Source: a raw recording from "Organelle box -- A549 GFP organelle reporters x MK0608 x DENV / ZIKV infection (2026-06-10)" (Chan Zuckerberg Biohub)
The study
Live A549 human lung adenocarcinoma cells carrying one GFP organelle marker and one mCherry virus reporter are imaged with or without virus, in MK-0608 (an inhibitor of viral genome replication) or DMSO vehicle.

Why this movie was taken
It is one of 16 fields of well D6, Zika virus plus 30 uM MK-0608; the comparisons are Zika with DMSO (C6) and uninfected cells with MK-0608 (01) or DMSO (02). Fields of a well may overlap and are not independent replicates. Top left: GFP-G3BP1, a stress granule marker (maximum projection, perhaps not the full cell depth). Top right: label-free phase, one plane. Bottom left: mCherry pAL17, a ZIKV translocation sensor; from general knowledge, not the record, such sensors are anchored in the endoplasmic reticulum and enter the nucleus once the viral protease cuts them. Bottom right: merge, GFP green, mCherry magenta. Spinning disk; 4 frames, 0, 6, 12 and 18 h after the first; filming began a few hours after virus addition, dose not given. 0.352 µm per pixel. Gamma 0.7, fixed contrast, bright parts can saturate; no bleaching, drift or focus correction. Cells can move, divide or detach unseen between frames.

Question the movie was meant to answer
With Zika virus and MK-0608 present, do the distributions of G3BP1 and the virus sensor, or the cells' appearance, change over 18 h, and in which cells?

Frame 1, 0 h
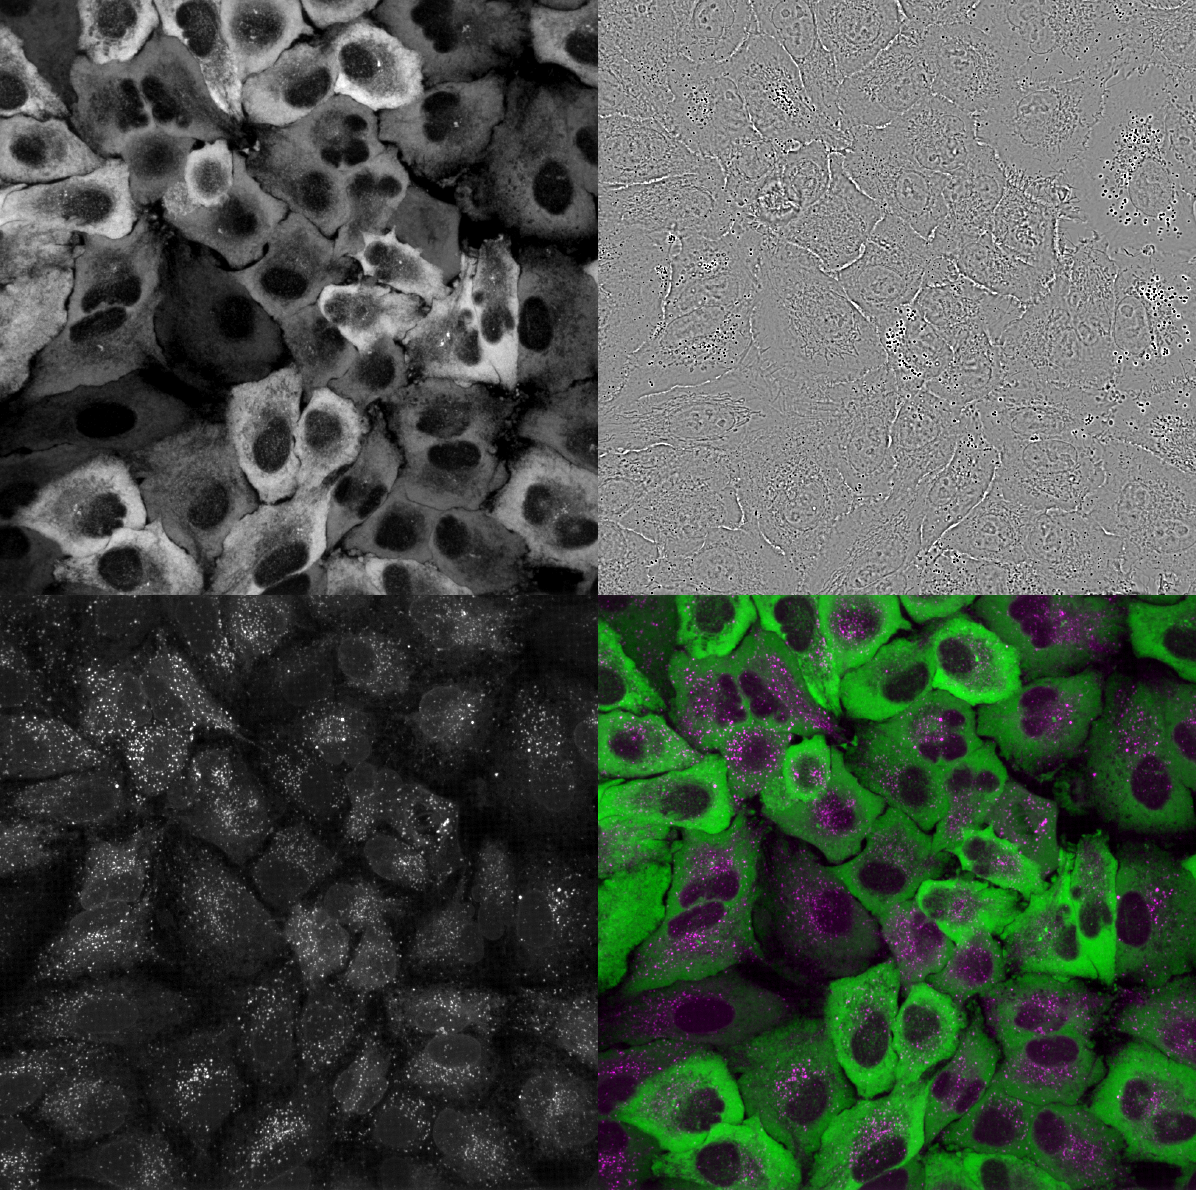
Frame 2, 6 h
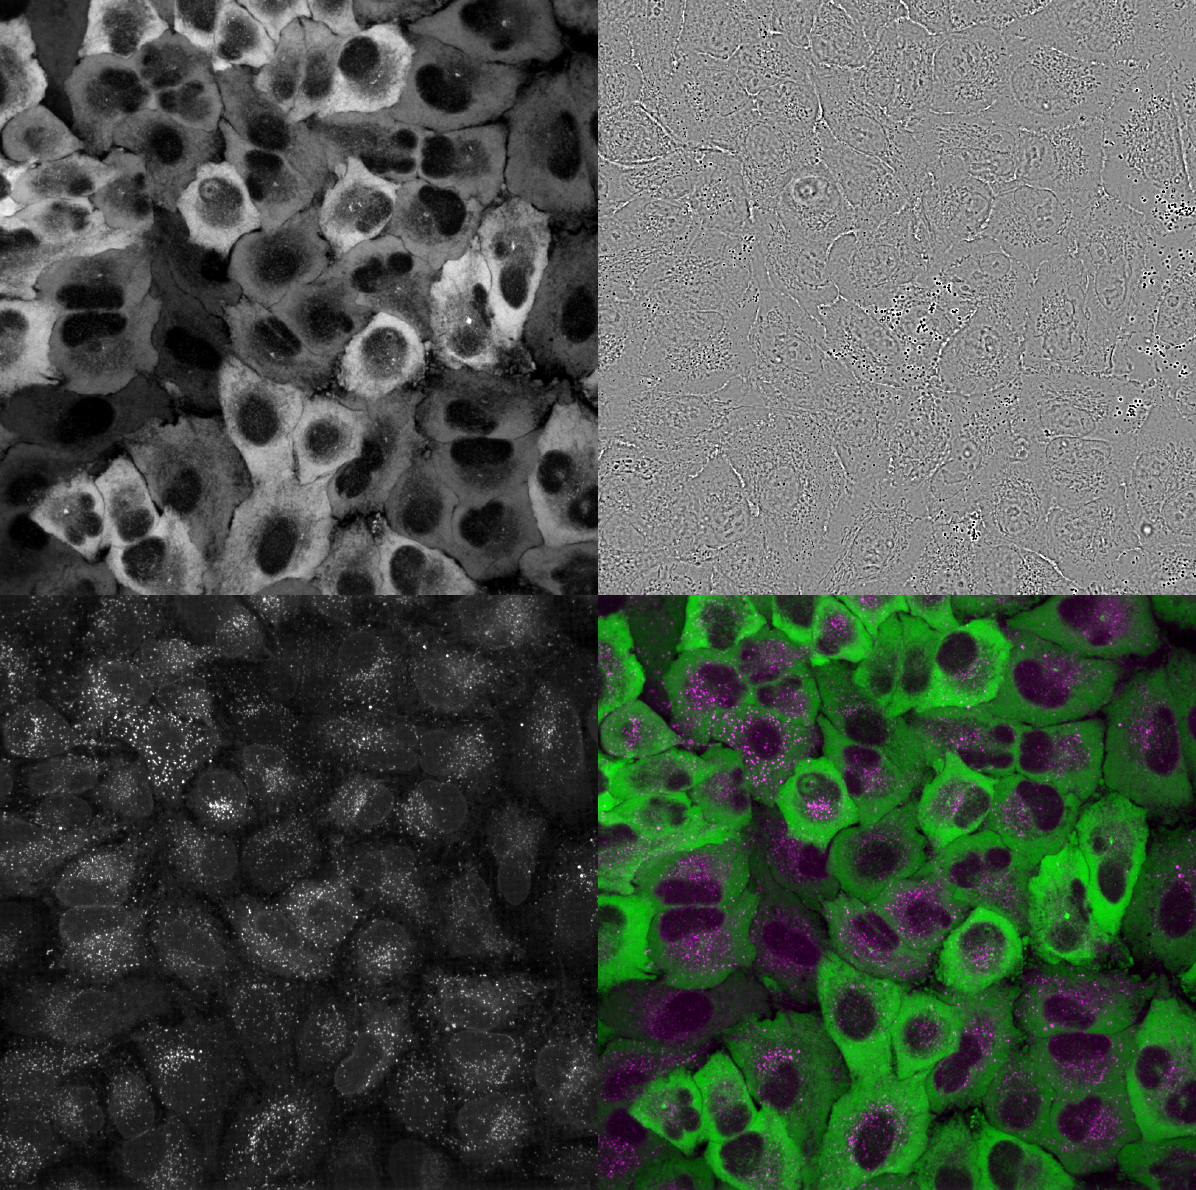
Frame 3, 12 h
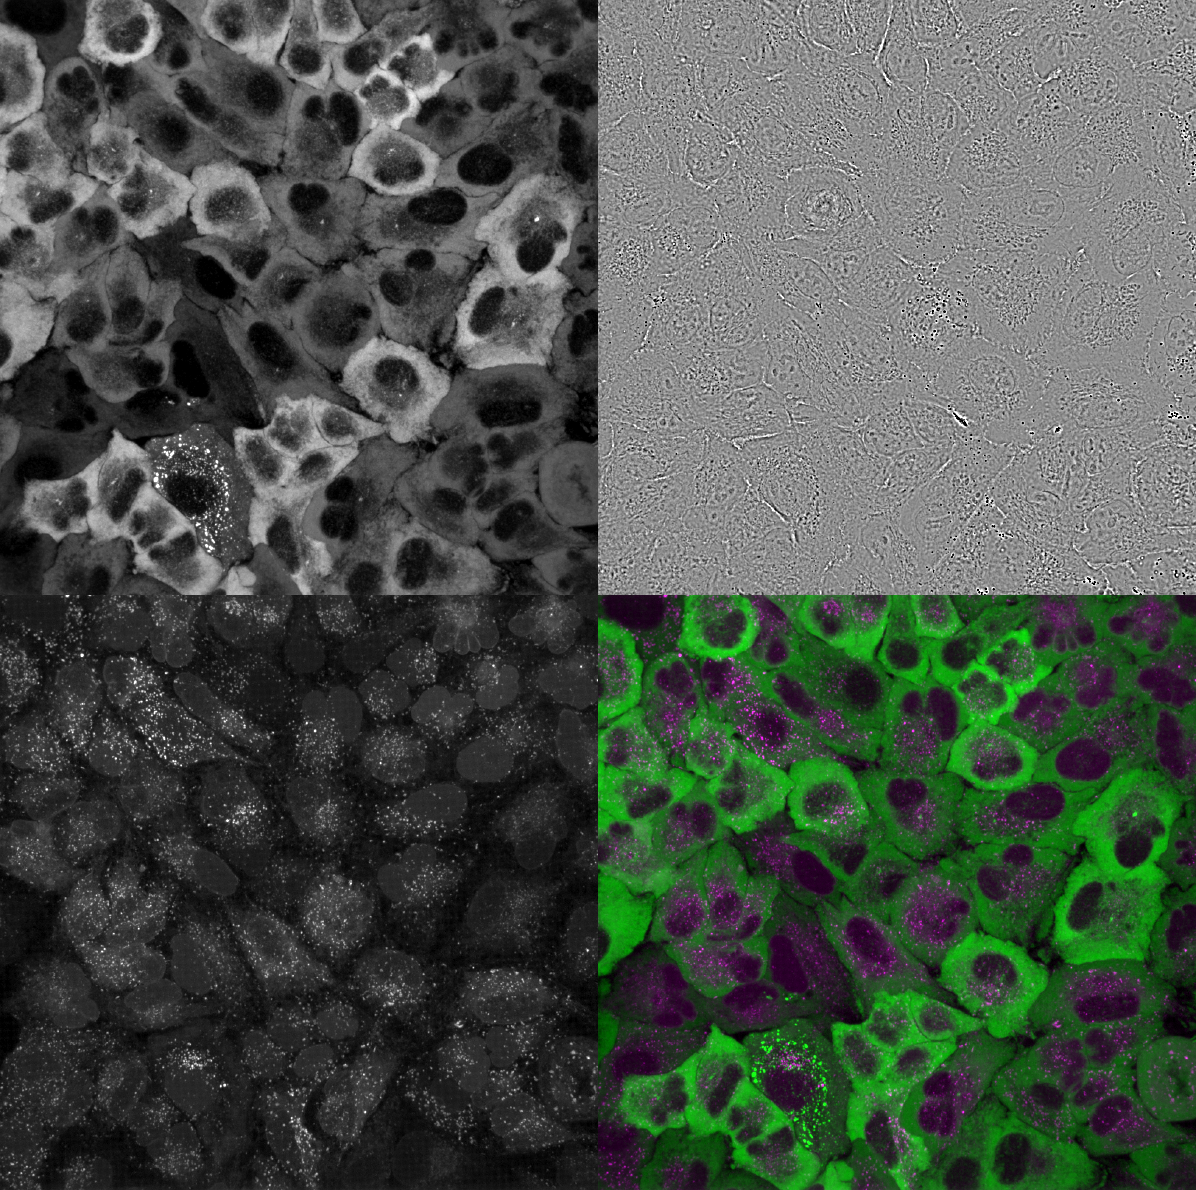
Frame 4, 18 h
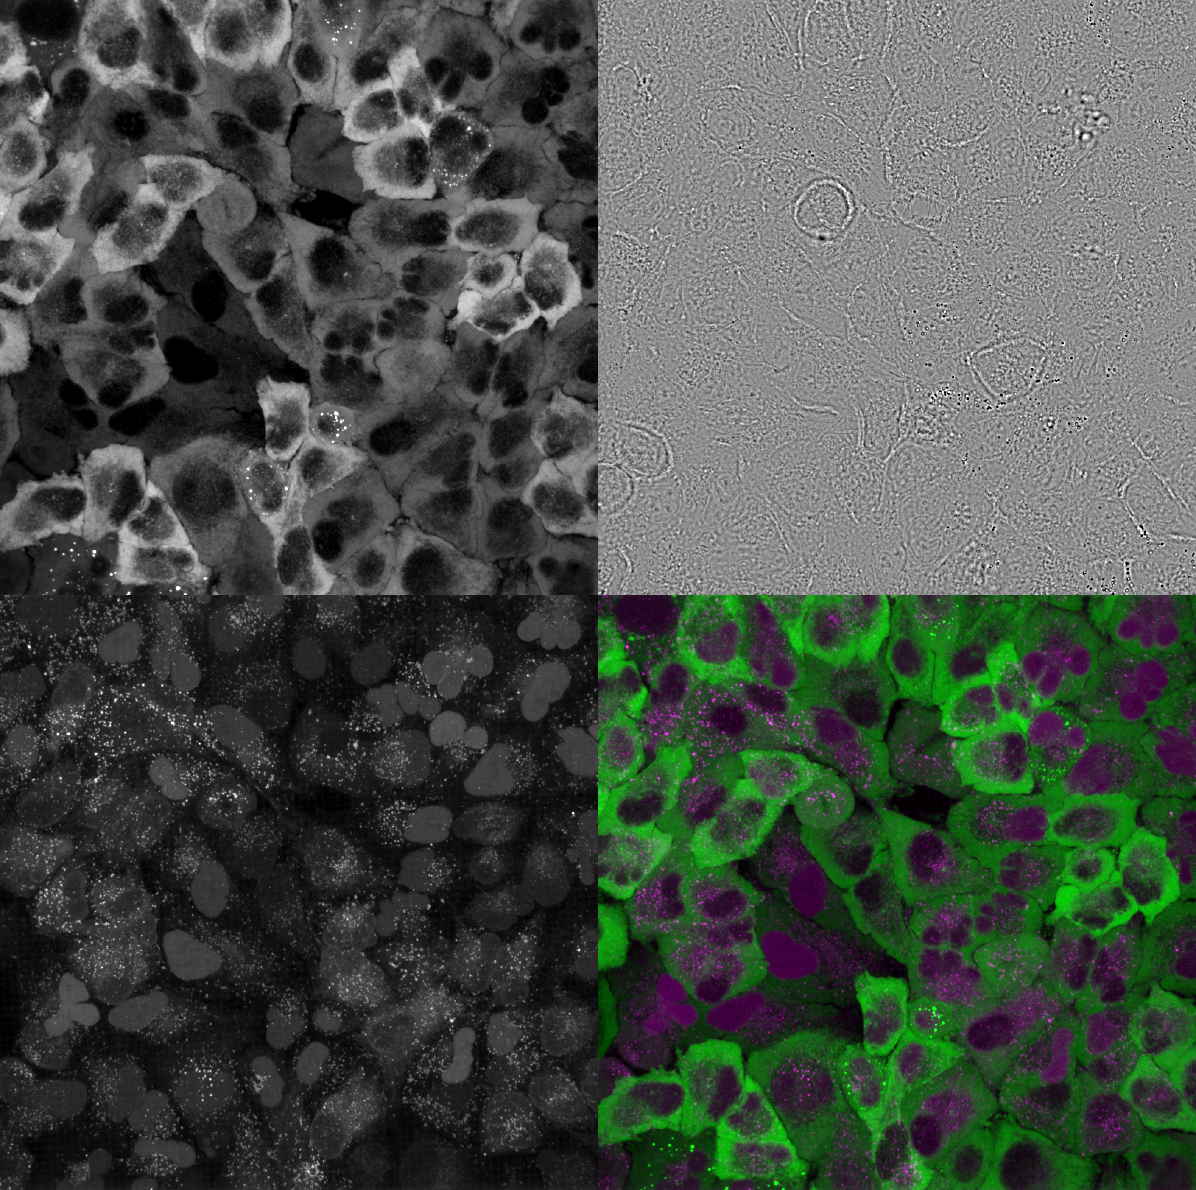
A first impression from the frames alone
Condensates and nuclear sensor do not follow one fixed order in single cells. Seen: at 12 h the most granular cell has only modest nuclear sensor (about 1.8 times cytoplasm). At 18 h some granular cells reach about 4 to 6 times, others near the edges are less filled, and most strongly filled nuclei belong to smooth cells. Inference: protease activity and RNA sensing may be separate stages or fates. Double-stranded RNA may trip PKR or RNase L before much protease builds up in some cells, while others produce protease without a lasting response. Transient granules missed between frames would give the same picture.

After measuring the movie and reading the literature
Granules and virus sensor are loosely linked
In Zika-exposed lung cells granules and the viral protease sensor do not always go together: three followed cells had granules while the sensor was still at the level of uninfected cells, and two of them lost the granules within six hours, but whether the virus caused those granules was not tested.

Untested first: no marker here shows infection, dsRNA, PKR or RNase L, the uninfected DMSO movies were not opened, and sensor-first cells were not counted one by one. G3BP1 condenses when translation stops or RNA is cut during sensing; the mCherry sensor enters the nucleus after viral protease cuts it (general knowledge, not in the record).

The two signals are not tightly coupled. In the main movie (Zika plus MK-0608) one lower-left cell was smooth at 0 and 6 h, held 90 granule spots at 12 h and was smooth at 18 h. Its nuclear-to-cytoplasmic sensor ratio was 0.9, 0.9, 1.3 and 2.4; another set of regions gave 1.2, 1.55, 1.4 and 2.5. At 12 h it was within the range of uninfected cells, and at 18 h marginal. The first reader did not notice the loss of granules. It means that a smooth, filled cell may have had granules in an unseen interval. At 18 h granular cells had ratios of 2.8-3.5, and 10 of 16 filled nuclei had at most one bright granule nearby.

Two further cells, chosen by eye, were granular with low sensor at 6 h: one in D6_9, smooth by 12 h and still low in sensor by eye; one in DMSO field C6_2, granular through 18 h. So 3 of 3 followed early granular cells had low sensor, and 2 of 3 lost their granules. This is no rate, and these cells may be stressed for other reasons. One uninfected drug field had no comparable cell, too small a control.

The DMSO population points the other way for most cells: filled nuclei beside granules rose from 2 of 21 at 6 h to 31 of 63 at 12 h and 51 of 84 at 18 h, suggesting that filling commonly comes first. Three MK-0608 fields at 18 h gave 11 of 52, compatible with delay; each condition is one well. A C6_2 cell went from neither signal to both between frames, order unresolved.

Maximum projection and crowding could assign a neighbour's granules to a filled nucleus, though not easily in the main 12 h cell.

The reader's pattern is real in part; separate stages or fates cannot be told from 6 h frames. Nearest opened work: about 10% of Zika-infected A549 cells hold stress granules at 24 h; dengue NS3-positive cells differ in RNase L activation; sporadically oscillating granules are cited for dengue. What is left as new is only the live pairing of protease sensor and G3BP1. Frames every few minutes followed by dsRNA and phospho-eIF2alpha staining would decide.

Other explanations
1. One fixed order, sensor then granules, with brief granules missed between frames. It explains any smooth filled cell; the main cell proves that a granule phase can be that short (gone in <=6 h). Against: 3 of 3 early granular cells had low sensor. It survives if those cells are not virus-driven. ~15% as the whole account.
2. Sporadic stress unrelated to virus explains the early granular cells, beside an ordinary sensor-then-granule sequence. For: 2 of 3 recover; the D6_9 cell never fills visibly; another granular cell in that frame looks abnormal or dying; irregular crowded granules in the main cell. Against: 0 bright granular cells in one uninfected drug movie, too small a control for a rare event; 2 of 3 later show some sensor rise. ~25%.
3. Early irregular granules are PKR-type stress granules and later round sparse ones RNase L bodies: published morphology allows it; untested here; ~35% true as a sub-hypothesis compatible with the others.
4. Reporter limits: weak reporter or translation arrest hides protease activity, especially the dim C6_2 cell (nuclear signal 0.030-0.047). Contributes; not excluded.
5. Projection or processing: GFP is a maximum projection, so granules from an overlapping cell could be assigned to the wrong nucleus; the projection used for mCherry is not stated; crowding by 18 h makes this worse. It could produce some of the granular/filled counts. It is unlikely for the main 12 h cell, whose granules fit one cell outline with depleted diffuse GFP. Saturated pixels are few.

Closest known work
NEAREST OPENED: PMC10830107 (passages): A549, 10% of ZIKV-infected cells contain SGs at 24 h, nearly all p-eIF2alpha positive; SGs versus smaller rounder RNase L bodies. Same virus and cell line, minority granular. Differs: fixed, no protease sensor, no order. Left as new: only the joint live timing of a protease sensor and G3BP1.
PMC8177694 (passages): DENV NS3-positive A549 cells with and without RNase L activation; same uncoupling between cells, fixed at 48 h.
PMC5225315 (passages): DENV/ZIKV suppress SGs; cites few sporadically oscillating SGs in DENV-infected Huh7 (Ruggieri 2012, PMC3873964, not opened). Same: reversible granules.
PMC9640912 (passages): live ER-anchored sensor, DENV in U2OS, entry from ~8 h, half-maximum ~14 h; no G3BP1.
PMC7008361 (passages): live SG and RNase L body assembly after poly(I:C); no virus sensor.
PMC13497286 (passages): live G3BP1 with SFV/MHV, granules form and dissolve; other viruses.
PMC6613768 (passages): ZIKV disrupts arsenite SGs. PMC4862633 (abstract only): 7DMA (MK-0608) inhibits ZIKV.

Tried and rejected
Automatic GFP-dark nuclei with watershed merged cells and gaps; rejected for single-cell ratios, used only as a rough uninfected range. Its per-cell >=5-spot count gave 1-8 false granular cells per uninfected frame; the rounder-spot cluster test gave 3 tiny groups (5-6 spots) in uninfected at 0 h and none later, against 20-96 spots in obvious granular cells, but also small groups (5-7) at 0 h in infected fields. The filled-nucleus test gave 0-3 calls per uninfected frame, so small counts are background; 4 were called at 0 h in the main movie. Spots go to the nearest filled nucleus within 25 px, so neighbours' granules can be miscounted. Several hand ROIs in a check were misplaced (edge cell, smooth 23, C6_2 middle cell at 12 h, possibly C6_2 lower-left at 12-18 h) and were redone; the dim-neighbour ROI in a check covers puncta, so a range is given. Filling level did not separate granular from smooth filled cells at 18 h. Not done: uninfected DMSO (five-movie limit reached), per-cell sensor-first count, N/C of the D6_9 cell after 6 h.

